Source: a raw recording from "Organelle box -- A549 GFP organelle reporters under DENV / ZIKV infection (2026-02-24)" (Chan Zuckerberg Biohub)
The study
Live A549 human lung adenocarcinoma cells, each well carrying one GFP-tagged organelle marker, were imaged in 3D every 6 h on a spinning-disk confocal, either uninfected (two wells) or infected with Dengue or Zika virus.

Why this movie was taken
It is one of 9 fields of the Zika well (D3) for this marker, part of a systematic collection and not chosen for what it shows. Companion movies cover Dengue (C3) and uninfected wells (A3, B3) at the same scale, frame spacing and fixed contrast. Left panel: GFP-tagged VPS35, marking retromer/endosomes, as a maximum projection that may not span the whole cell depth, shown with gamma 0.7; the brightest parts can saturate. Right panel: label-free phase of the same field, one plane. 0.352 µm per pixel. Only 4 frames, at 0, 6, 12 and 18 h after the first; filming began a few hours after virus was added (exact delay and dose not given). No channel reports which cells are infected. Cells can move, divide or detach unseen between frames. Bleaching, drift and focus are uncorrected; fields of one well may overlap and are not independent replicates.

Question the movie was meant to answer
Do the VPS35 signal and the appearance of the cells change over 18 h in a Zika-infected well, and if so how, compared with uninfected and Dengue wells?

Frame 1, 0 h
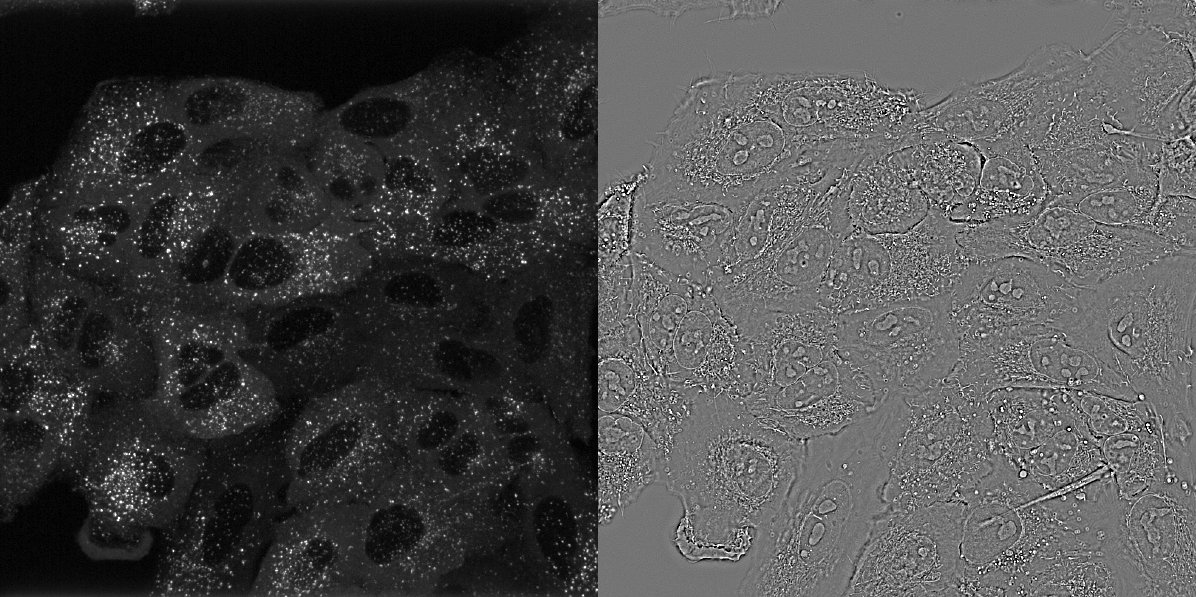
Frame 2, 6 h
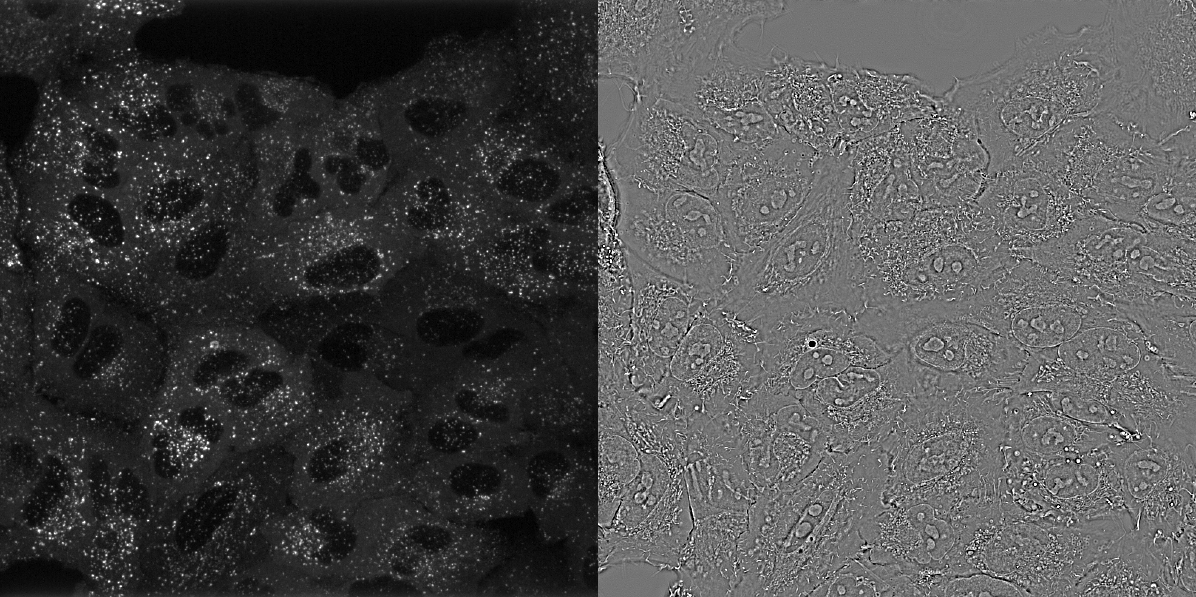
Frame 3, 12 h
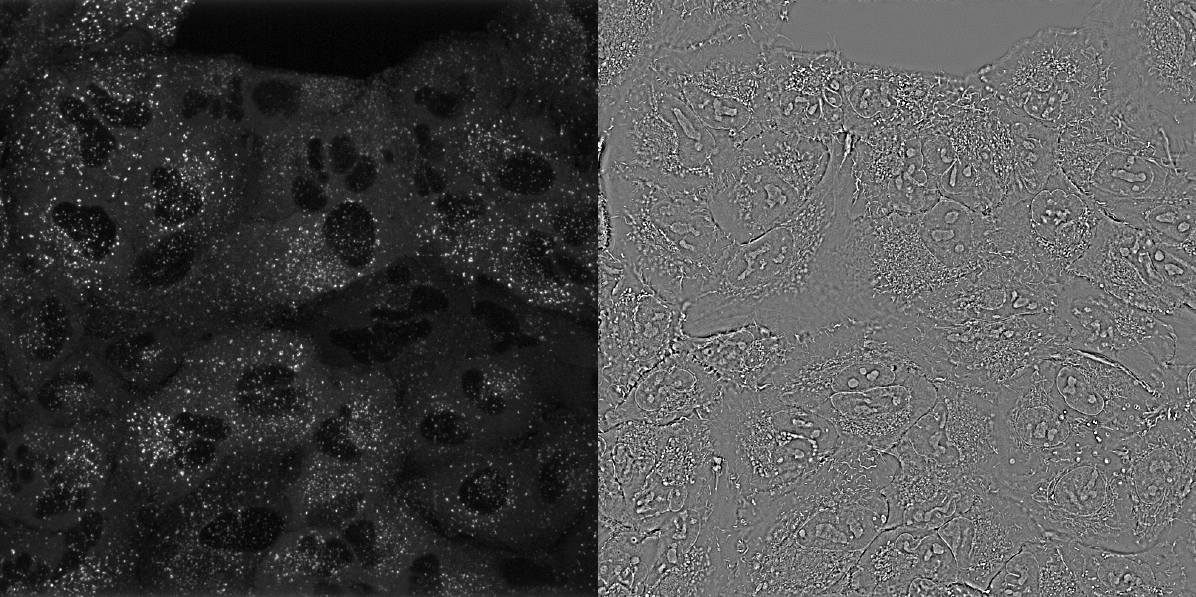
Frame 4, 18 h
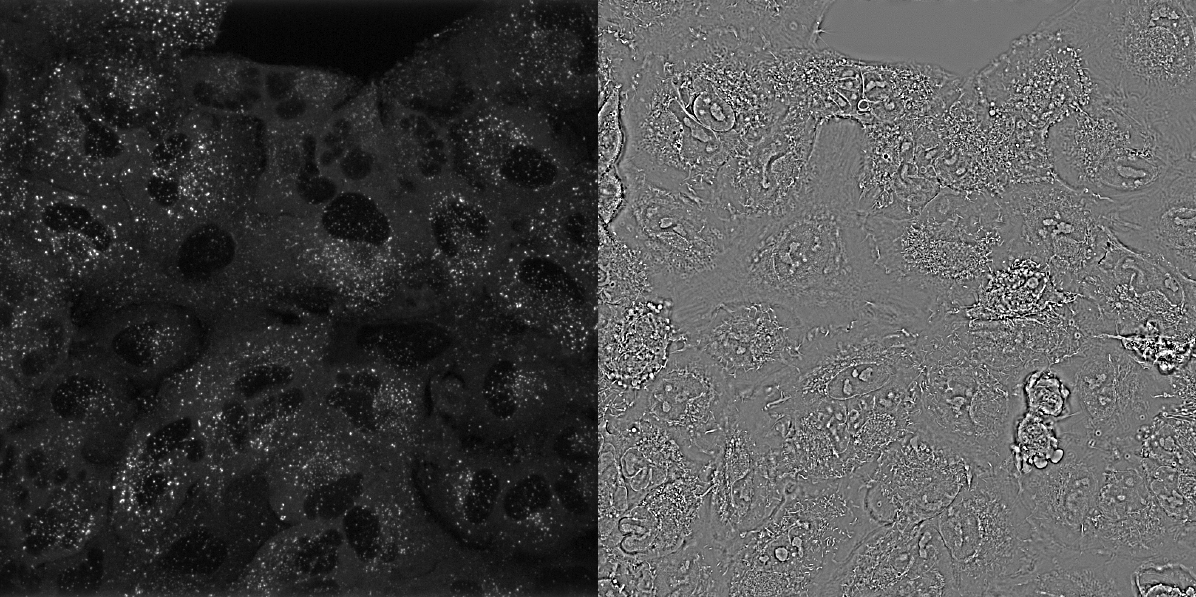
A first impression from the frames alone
Cluster of cells with multi-lobed or fragmented nuclear profiles and few retromer puncta. Seen: from 6 h several adjoining cells show several rounded, VPS35-excluding profiles packed together instead of one oval nucleus. The pattern persists in that region to 18 h, and these cells carry fewer and fainter VPS35 puncta than their neighbours. At 0 h the same region held mostly oval nuclei and a pair of rounded cells. Inference: the cause could be multipolar or slipped mitosis, cell fusion, or nuclei lobed by perinuclear viral replication membranes. Clustering in one patch would fit local spread of infection or one abnormal lineage. The profiles are negative shadows, so some could be large vacuoles or folds rather than chromatin. Uninfected A549 cells can also be lobed.

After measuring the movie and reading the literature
Lobed nuclei with fading retromer spots
In one patch of a Zika-exposed well, 3-4 neighbouring lung cells have nuclei split into several lobes while the bright retromer spots around them fade over 18 hours; similar nuclei also occur in uninfected wells, so a viral cause is not shown.

Three tests that a Zika claim needs cannot be run here: viral antigen per cell, a DNA label, and frames close enough to follow each nucleus. The available test on fields other than the one that raised the question is inconclusive: 9 of 57 cells in two other Zika fields are multi-lobed at 18 h, against 4 of 59 uninfected (about p = 0.15, hand approximation from a check counts).

What is seen is sound. In one patch, 3-4 adjoining cells show several packed dark profiles each at 6, 12 and 18 h. Phase shows nucleoli inside most larger ones, so they are mainly nuclear lobes. Two rounded cells at the same place already have two profiles each at 0 h. A maximum projection could exaggerate notches or hide bridges, so lobed is justified and fragmented is not.

Retromer spots in the patch fade from typical brightness (rank 0.56) to among the lowest in the field (0.01), at all three thresholds. Spot number does not stand out. The whole field also dims, but less; diffuse GFP in the patch falls somewhat and stays above the field median. The patch was selected for looking dim.

Including the discovery field, 18 of 89 Zika cells are multi-lobed at 18 h, against 4 of 59 uninfected and 2 of 25 Dengue (Zika against uninfected nominal p = 0.03). At 0 h they were 2 of 65, 1 of 39 and 0 of 21. Scoring was by one person who had seen the movies, and there is one Zika well. One Zika field (2 of 26) matches controls. Puncta are dimmer round lobed nuclei when Zika fields are pooled (p = 0.03), but no field is significant alone, and the direction reverses in Zika-1 and in uninfected2_0. Bright-spot amplitude declines in 4 of 4 infected fields and not in 2 of 2 uninfected, although median amplitude falls 9% in one uninfected field.

My leading inference, about 40%, is infection-associated lobing of interphase nuclei round a perinuclear viral compartment. Ordinary A549 heterogeneity (about 35%) is nearly as good, since a dim lobed cell is also seen without virus. Abnormal mitosis (about 18%) could explain the central pair, and multipolar spindles are reported in other Zika-infected lines.

The nearest paper opened, PMC13288479, shows one-sided, caged Zika replication vesicles beside the nucleus in A549, without lobed nuclei or VPS35 in the passages read. The co-occurrence described here is what might be new. No paper accompanies the record. Scoring the archive's virtual nuclear stain in all nine Zika and seventeen uninfected fields by someone unfamiliar with them, with DNA and antigen staining, would decide it.

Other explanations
(a) Ordinary A549 nuclear heterogeneity with clustering by chance or lineage; about 35%. For: 4/59 uninfected cells, Zika-1 and Dengue at control level, weak held-out comparison. Against: nominal pooled excess at 18 h, not at 0 h.
(b) Abnormal mitosis or slippage; about 18%. For: two adjacent small rounded cells at 0 h with two profiles each could be sisters; Zika and Dengue are reported to cause multipolar spindles in other lines; slippage gives deformed nuclei. Against: no mitosis seen here; further cells look lobed later. It may still explain the central pair.
(c) Cell fusion; about 3%. Against: some boundaries between patch cells appear in phase.
(d) Vacuoles, folds or projection; about 4% for the larger profiles. Against: nucleoli inside. A maximum projection could deepen notches or hide thin bridges between lobes, so 'fragmented' is not shown.

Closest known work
Nearest opened: PMC13288479 (passages). Same virus and cell line: Zika replication vesicles cluster on one side of the nucleus in A549, with a vimentin cage around them and a microtubule cage around vesicles and nucleus. The passages read do not report multi-lobed nuclei or VPS35. Left as possibly new: lobed nuclei and fading retromer spots in the same patch, with cause unproven.
PMC8699624 (opened, word search for nuclear shape gave no match; abstract): toroidal Zika viroplasm organised by microtubules.
PMC13517270 (passages): NS3-driven compartment at the nuclear periphery; Zika's own is toroidal 96% of the time.
PMC10754076 (passages): Zika compartments converge near the nucleus over time; nuclear deformation not in the passages.
PMC5303270 (passages): Zika and Dengue cause extra centriolar foci, and Zika multipolar spindles in HeLa and CHME-5 but not RPE-1; not A549, not interphase lobes.
PMC13672370 (passages): mitotic slippage softens nuclei, deformed by microtubules; no infection.
Abstract only: PMC5180086, mitosis abnormalities in Zika-infected neural progenitors; PMC6199859, polynucleated A549 giants under staurosporine.

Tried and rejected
Automatic segmentation was rejected: the overlay shows it outlines thin cytoplasm and edges. Its output did not support a Zika-specific change consistently; the fraction of low-solidity profiles rose 0.62 to 0.81 in the main movie and 0.63 to 0.73 in Dengue, was flat in Zika-1 (0.85, 0.85) and Zika-5 (0.74, 0.76), and fell in both uninfected fields (0.73 to 0.54; 0.75 to 0.63).
Manual scoring of shuffled tiles: one scorer who had already seen the movies, approximate denominators, cells at tile borders may be counted twice, and borderline bilobed or ring-shaped nuclei scored negative in controls and Zika alike; a different cut could change the contrast.
Spot density was uninformative. The 45-pixel circles used for puncta include neighbouring cells. Lineage tracking was not attempted (6 h gaps). Searches on Zika with retromer or sorting nexins and with micronuclei or multinucleation gave no matching report.

